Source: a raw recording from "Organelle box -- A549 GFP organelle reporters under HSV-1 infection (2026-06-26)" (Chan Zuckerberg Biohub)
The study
Live human A549 lung adenocarcinoma cells, each well carrying one GFP-tagged organelle marker, are left uninfected or given mCherry-tagged herpes simplex virus 1 (HSV-1) at MOI 3 and imaged by spinning-disk confocal every 3 h.

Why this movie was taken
It is one field of a collection pairing organelle markers with infection; nobody chose it for what it shows. For this marker there are 32 infected fields (wells B3, C3) and 9 uninfected fields (well A3); fields of one well may overlap and are not independent replicates. This field is infected. Top left: GFP-tagged SLC3A2, a plasma membrane marker, as a maximum projection that may not span the cells' whole depth. Top right: label-free phase, one plane. Bottom left: the virus's mCherry, which fills infected cells, one plane. Bottom right: Hoechst (DNA), one plane. Seven frames, at 0, 3, 6, 9, 12, 15 and 18 h after virus was added; 0.352 µm per pixel. Cells can move, divide or detach unseen between frames. Fluorescence is shown at fixed contrast with gamma 0.7, and the brightest parts can saturate. Bleaching, drift and focus are uncorrected.

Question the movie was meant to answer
None is stated for this field. It can be used to ask whether, when and how the membrane marker, cell shape, viral mCherry and DNA stain change after virus is added, compared with uninfected fields.

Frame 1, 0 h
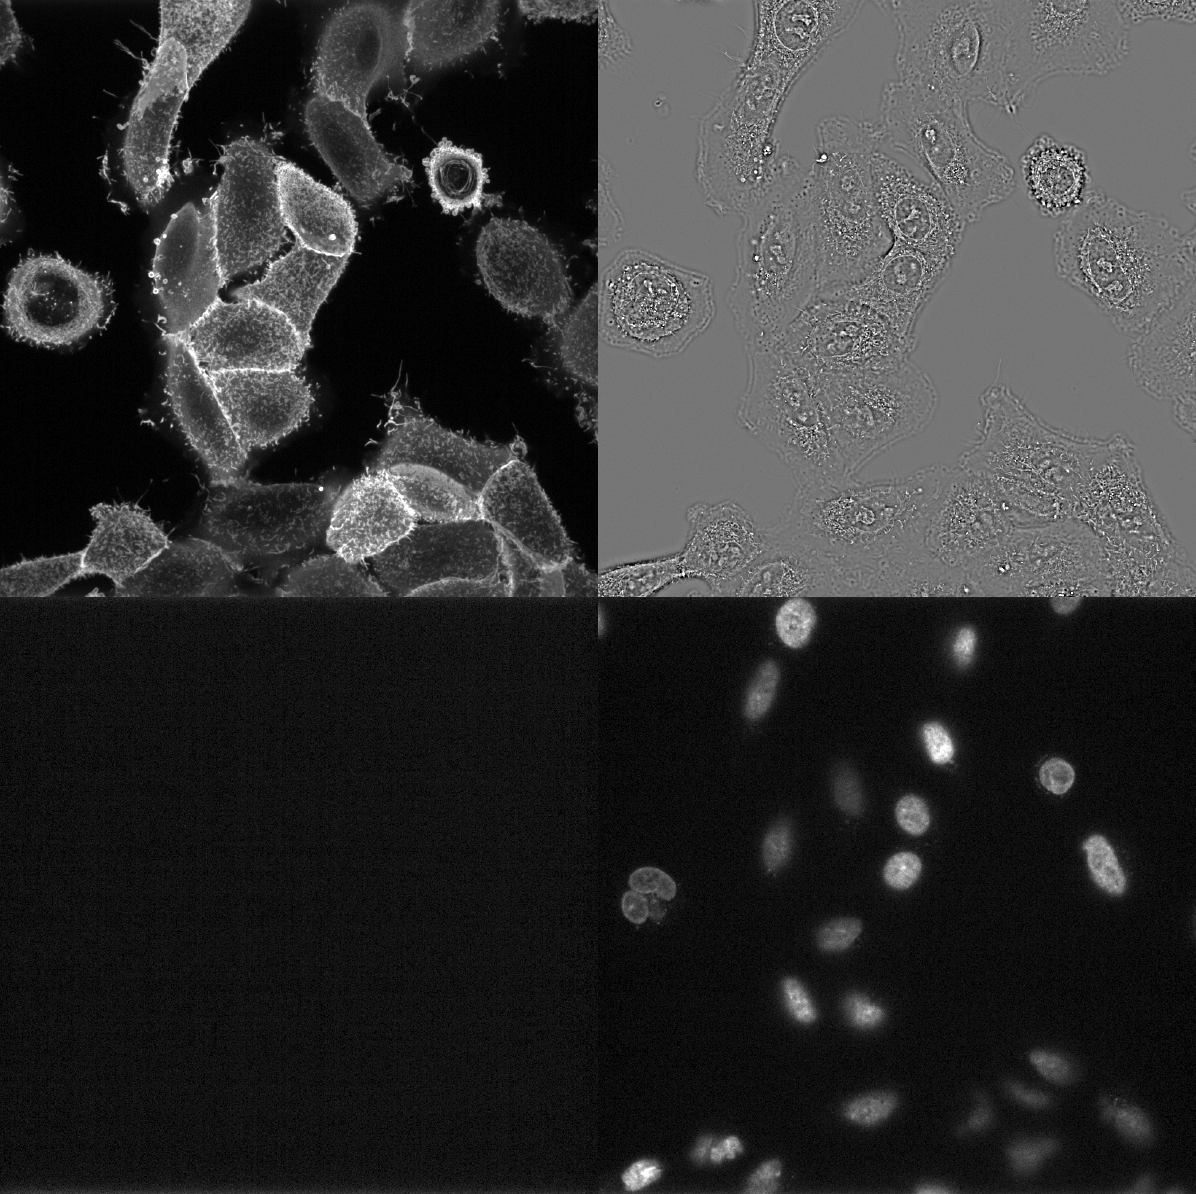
These A549 cells are epithelial-like lung carcinoma cells, spread in loose islands and joined along shared borders. Their GFP-tagged SLC3A2 (CD98 heavy chain) is a membrane glycoprotein known to pair with light chains such as LAT1 to carry amino acids, and to associate with β1 integrins, so it reports both the cell surface and a nutrient-uptake and adhesion complex. HSV-1 is known to bind receptors such as nectin-1, fuse with the cell membrane and send its DNA into the nucleus, where it replicates. The experiment asks how surface, shape and chromatin respond as viral genes, reported by mCherry, switch on.

At 0 h the cells show no sign of viral expression: mCherry is at background, as expected before viral protein can be made. SLC3A2 outlines the cells, marks short microvillus-like projections over their surfaces and fine fibres at free edges, and is brightest at contacts, probably because two membranes lie side by side there. Its level varies between neighbours. Most cells are flat, with oval, textured nuclei and visible nucleoli. A few cells are unusual already: one is small and rounded, one large cell standing apart has several nuclei or lobes, and a cell near the lower edge has a lobed nucleus, so those features cannot later be blamed on infection.

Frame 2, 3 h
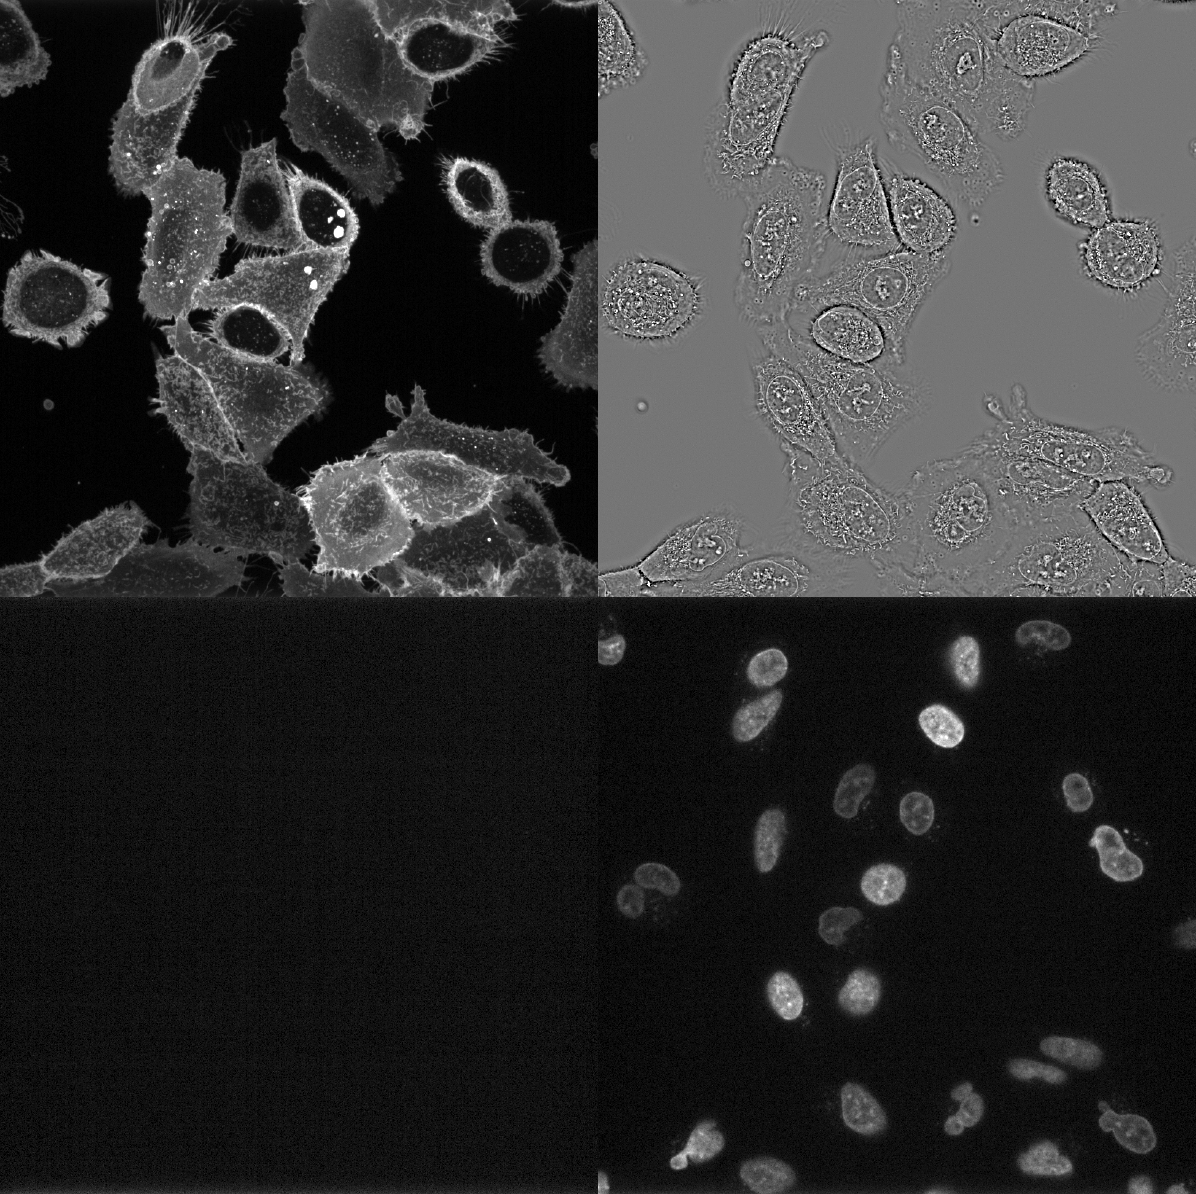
Some cells are pulling in and rounding before any viral expression can be detected, with mCherry still at background. In the central island, two or three cells have contracted, opening gaps at borders that were continuous, and single cells in the upper chain and at the upper right have done the same. The broad, flat cell near the small round one has also drawn into a ball. SLC3A2 rings these cells around a dark interior and marks short spikes, probably retraction fibres left at old attachments. Phase shows their sharper, thicker edges, so they have become taller, although a shifted focal depth may exaggerate the hollow look. Other cells remain flat and joined.

Bright SLC3A2 bodies have become larger or more numerous in two island cells, and small puncta are clearer in several others. These are probably endocytic compartments; one was already present at 0 h.

Entry and immediate-early genes are known to act before a reporter becomes visible. Ordinary motility is a weaker explanation, because cells in uninfected fields mostly stay flat and keep spreading over these 3 h, with only isolated rounded cells or pairs; stress from inoculation is not excluded. Some nuclei look lobed or budded, but the earlier lobed nuclei and changed focus make a viral cause uncertain.

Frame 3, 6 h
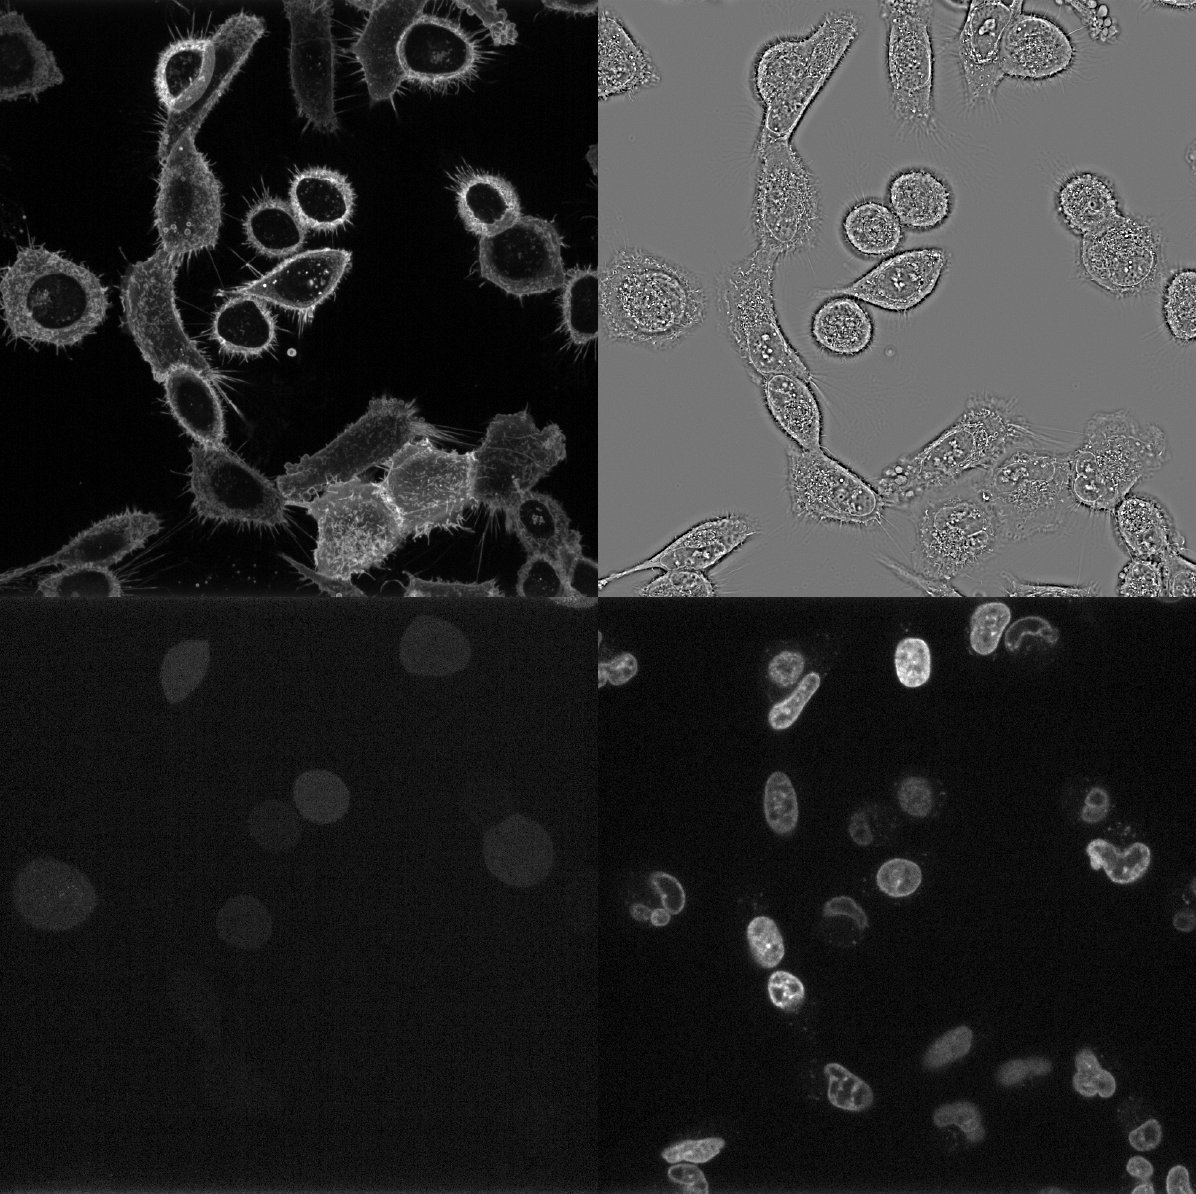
Viral gene expression is now visible: about seven cells within the field contain cell-filling mCherry, still weak. They include the central cells that contracted by 3 h and the formerly broad cell beside the small round one, so their early rounding now looks more likely to be viral. Rounding is not a clean readout, though: the small cell rounded from the start is only barely positive, and the broad one has partly respread. The two lower chain cells are also just above background.

In several mCherry-positive cells, Hoechst marks a thin crescent or rim around a dim nuclear interior. HSV-1 replication compartments are known to push host chromatin to the nuclear edge as they enlarge (PMC6832731), and that is the probable cause. The barely positive lower chain cells already have strongly clumped chromatin, so nuclear change can be well advanced while reporter output is still very low.

The central island has broken up, and neighbouring cells have narrowed, trailing SLC3A2-positive retraction fibres, probably through cytoskeletal contraction and weaker adhesion; cell cover falls from about 54% to 40% of the field. SLC3A2 still outlines the rounded cells. Their largest internal bodies have gone or shrunk, but in the large chain cell and the upper-right cell small SLC3A2 puncta now gather into one cluster. The lower cluster stays mostly flat without clear mCherry, showing that infection is uneven.

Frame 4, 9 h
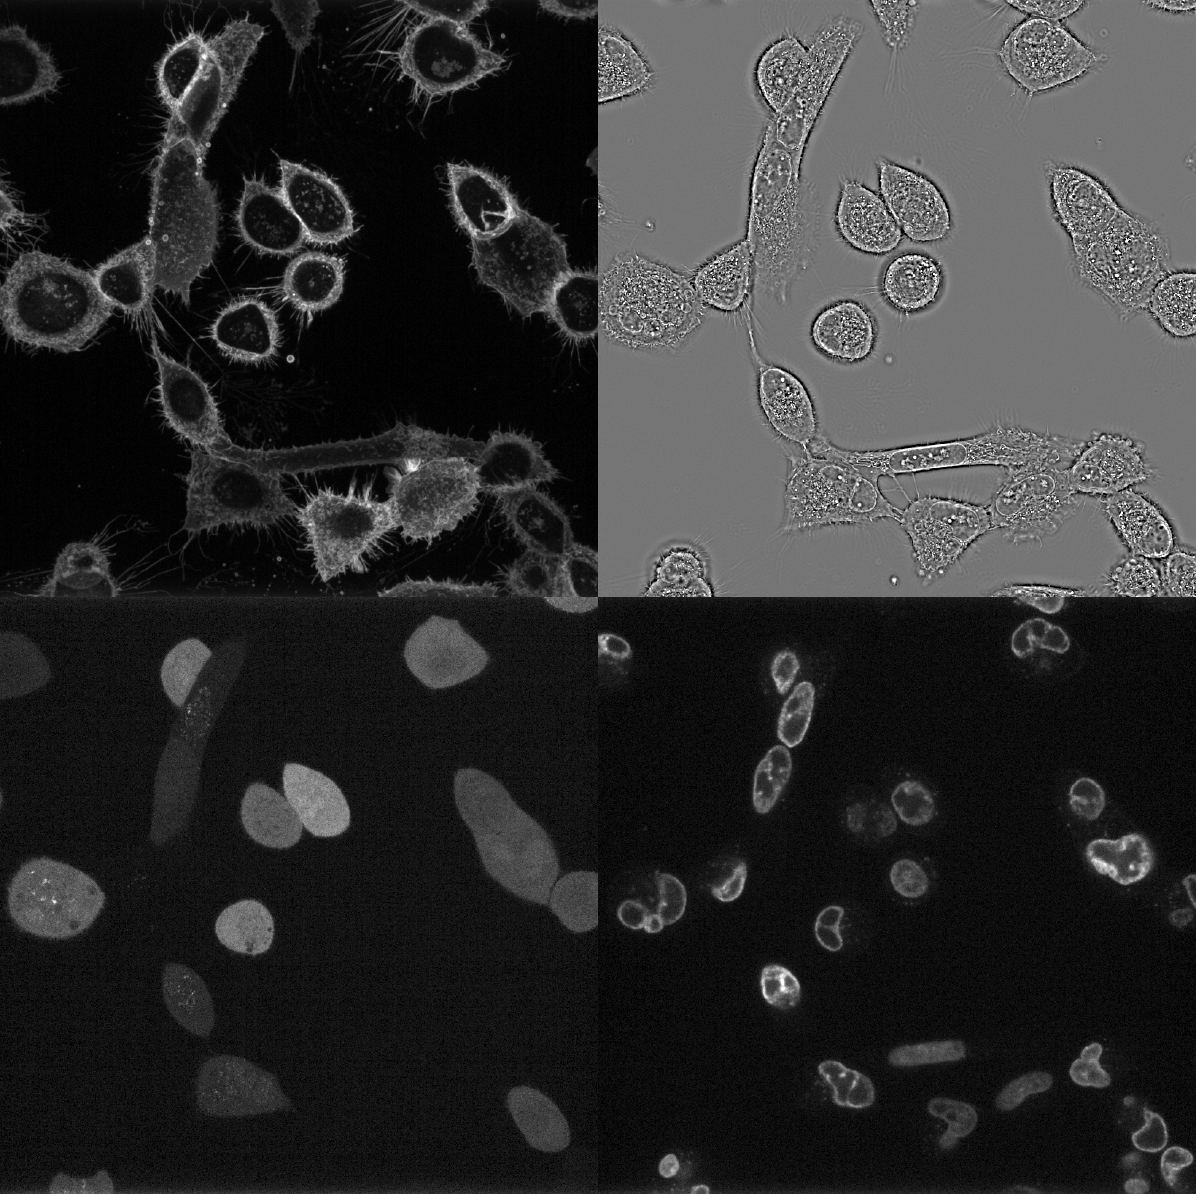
Viral gene expression is rising and appearing in more cells. mCherry has brightened several-fold in the cells positive at 6 h, and the two lower chain cells, barely above background then, are now roughly eight to ten times brighter. It is also newly visible in the other upper chain cells. mCherry now forms fine specks as well: mostly over the nuclei of one upper chain cell and the lower chain cells, but between the nuclei of the large chain cell. They may be viral assemblies or aggregates of the tagged product. The small chain cell has contracted and pulled away, and its Hoechst has shifted into a crescent although it has only a few mCherry specks and no measurable diffuse signal, which supports nuclear change before the reporter fills a cell.

Shape still does not track expression simply. The brightest central pair has become pointed and partly respread, while the mCherry-negative teardrop cell beside it has rounded. The lower cluster, also without clear mCherry, keeps fairly even chromatin as its SLC3A2-bright cells contract onto spikes and a neighbour stretches into a strap. Early infection, tension or motility could explain this.

The small, initially round cell and its broad neighbour now have nearly continuous mCherry. Fusion is possible, but SLC3A2 still marks a border, so separate infections remain plausible. SLC3A2 persists at infected surfaces, and its internal cluster in the upper-right cell has grown, probably an endocytic or secretory compartment.

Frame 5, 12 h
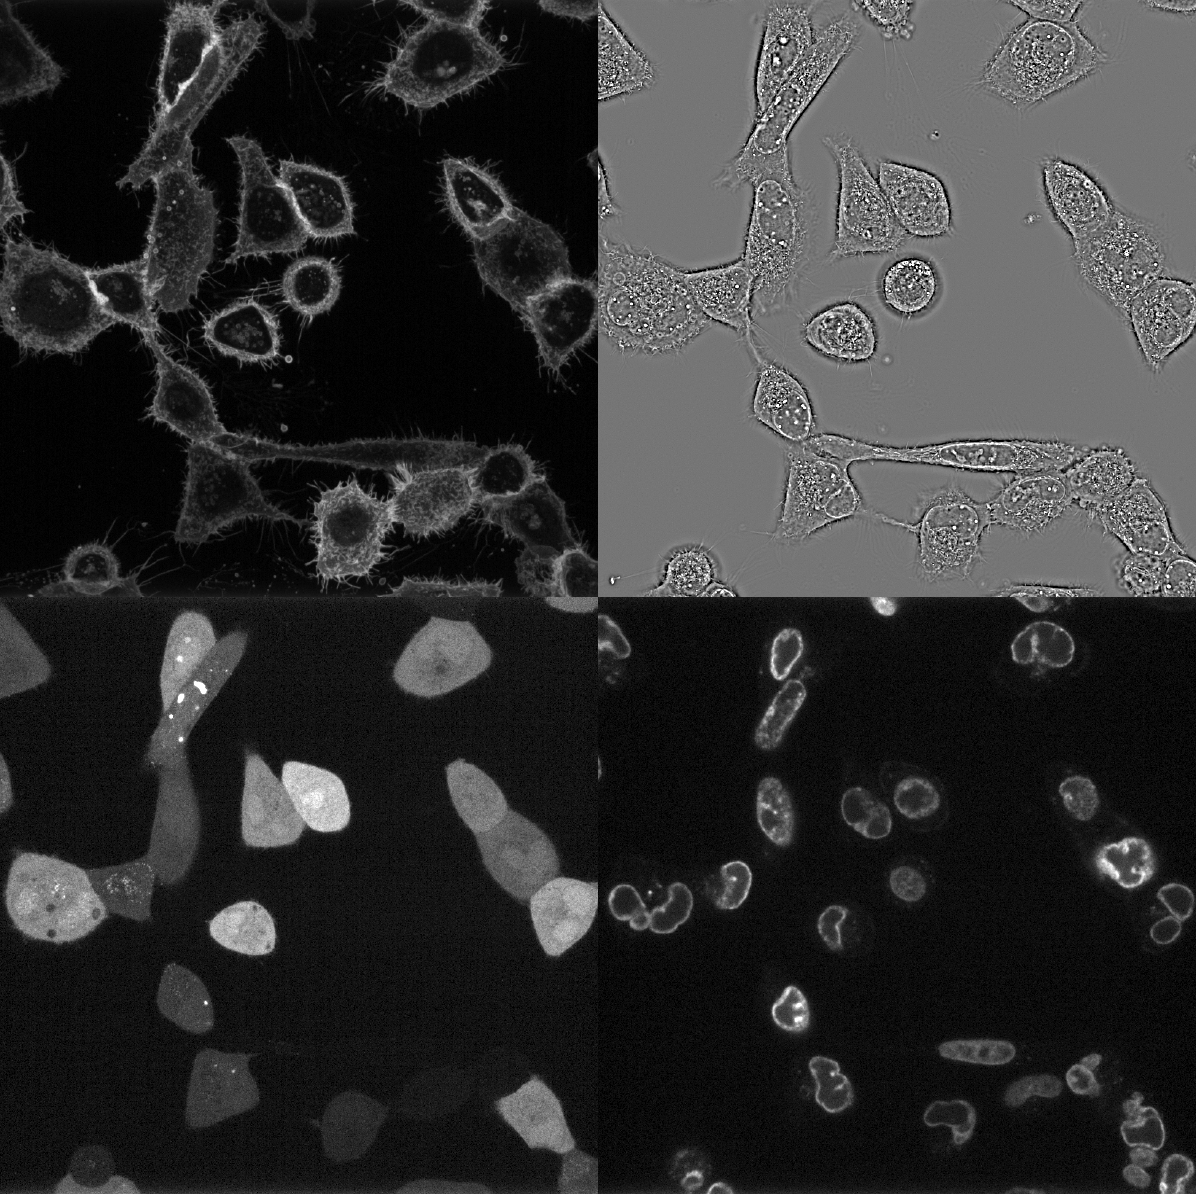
Viral expression keeps rising and reaching late cells without visible killing: mCherry brightens in most positive cells, and new ones cross the detection limit. The small chain cell now has weak diffuse mCherry with many specks, as its earlier chromatin crescent suggested. In the lower cluster, the spiky cell gains faint mCherry as its Hoechst becomes a rim around a dim interior, so its contraction may have been early infection; two of its neighbours are only just positive. The strap cell is at the detection limit, but dim patches have opened in its nucleus, probably early replication compartments. The central round cell still lacks mCherry and keeps even, granular chromatin.

mCherry has concentrated into bright bodies over the nuclei of the upper chain pair, larger than the specks seen in one of them at 9 h, and is modestly enriched in the brightest central cell's nucleus. The bodies could be nuclear viral assemblies or aggregates of the tagged product.

Several infected cells respread, including one of the central pair, and SLC3A2 brightens at some contacts, probably as membranes press together or overlap. Inside the upper-right cell, its SLC3A2 cluster has condensed into a few brighter bodies. The initially round cell and its broad neighbour now show a step in mCherry of about a fifth at their SLC3A2 border. At 9 h the broad cell was the brighter of the two; now it is the dimmer, so the fusion considered then looks less likely.

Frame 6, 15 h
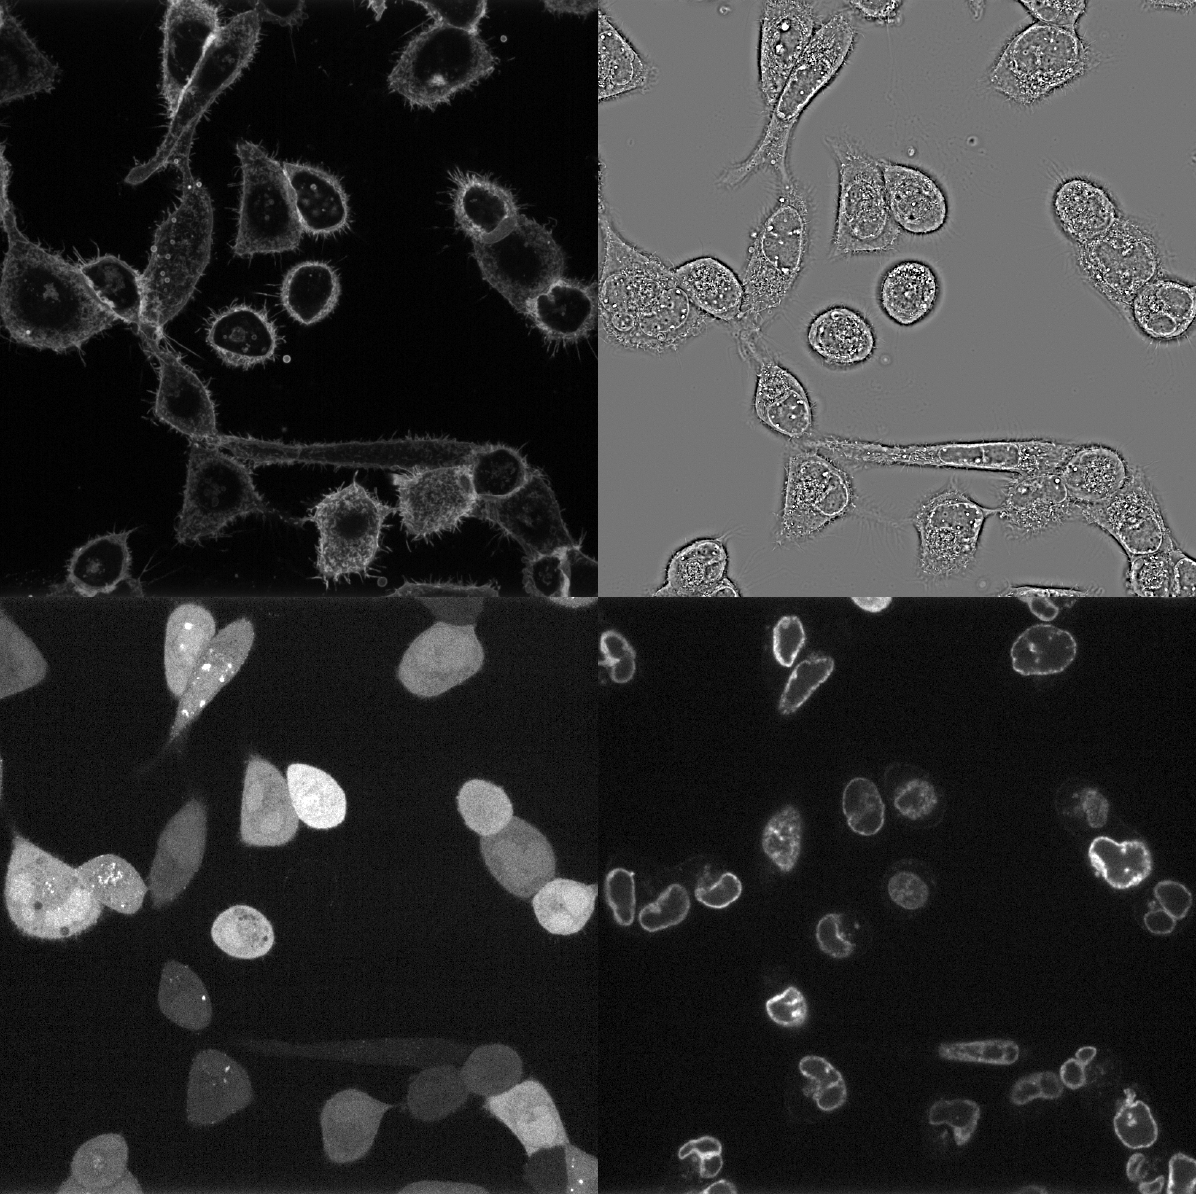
Infection has reached almost every cell here, and the late cells are repeating the earlier sequence. The strap cell now has clear though weak mCherry, its two just-positive neighbours have brightened roughly five- to ninefold, and the strap cell's Hoechst is becoming more rim-like, consistent with viral replication displacing its chromatin. The spiky cell and small chain cell have brightened three- to fourfold, whereas the two lower chain cells hardly change and remain dim, so cells differ in expression rate as well as onset. The central round cell still lacks internal mCherry and keeps granular, evenly spread chromatin, but a very faint, broken mCherry line has appeared along its edge.

In the large chain cell, mCherry is now clearly enriched in both nuclei, about 1.2 times the surrounding cytoplasm. Puncta in the small chain cell have brightened. In the lower upper-chain cell the bright bodies are spread around the nuclear margin, nearly all inside or against the Hoechst rim, so nuclear assemblies or aggregates remain the best reading there.

Adhesion keeps remodelling: that upper-chain cell has drawn its broad end into a tail, and the upper cell of the right-hand trio has rounded. SLC3A2 at the contact between the large and small chain cells has fallen by almost half, probably as membrane overlap eased, while the upper chain pair keeps its bright contact. SLC3A2 still encloses the infected cells, with no clear rupture.

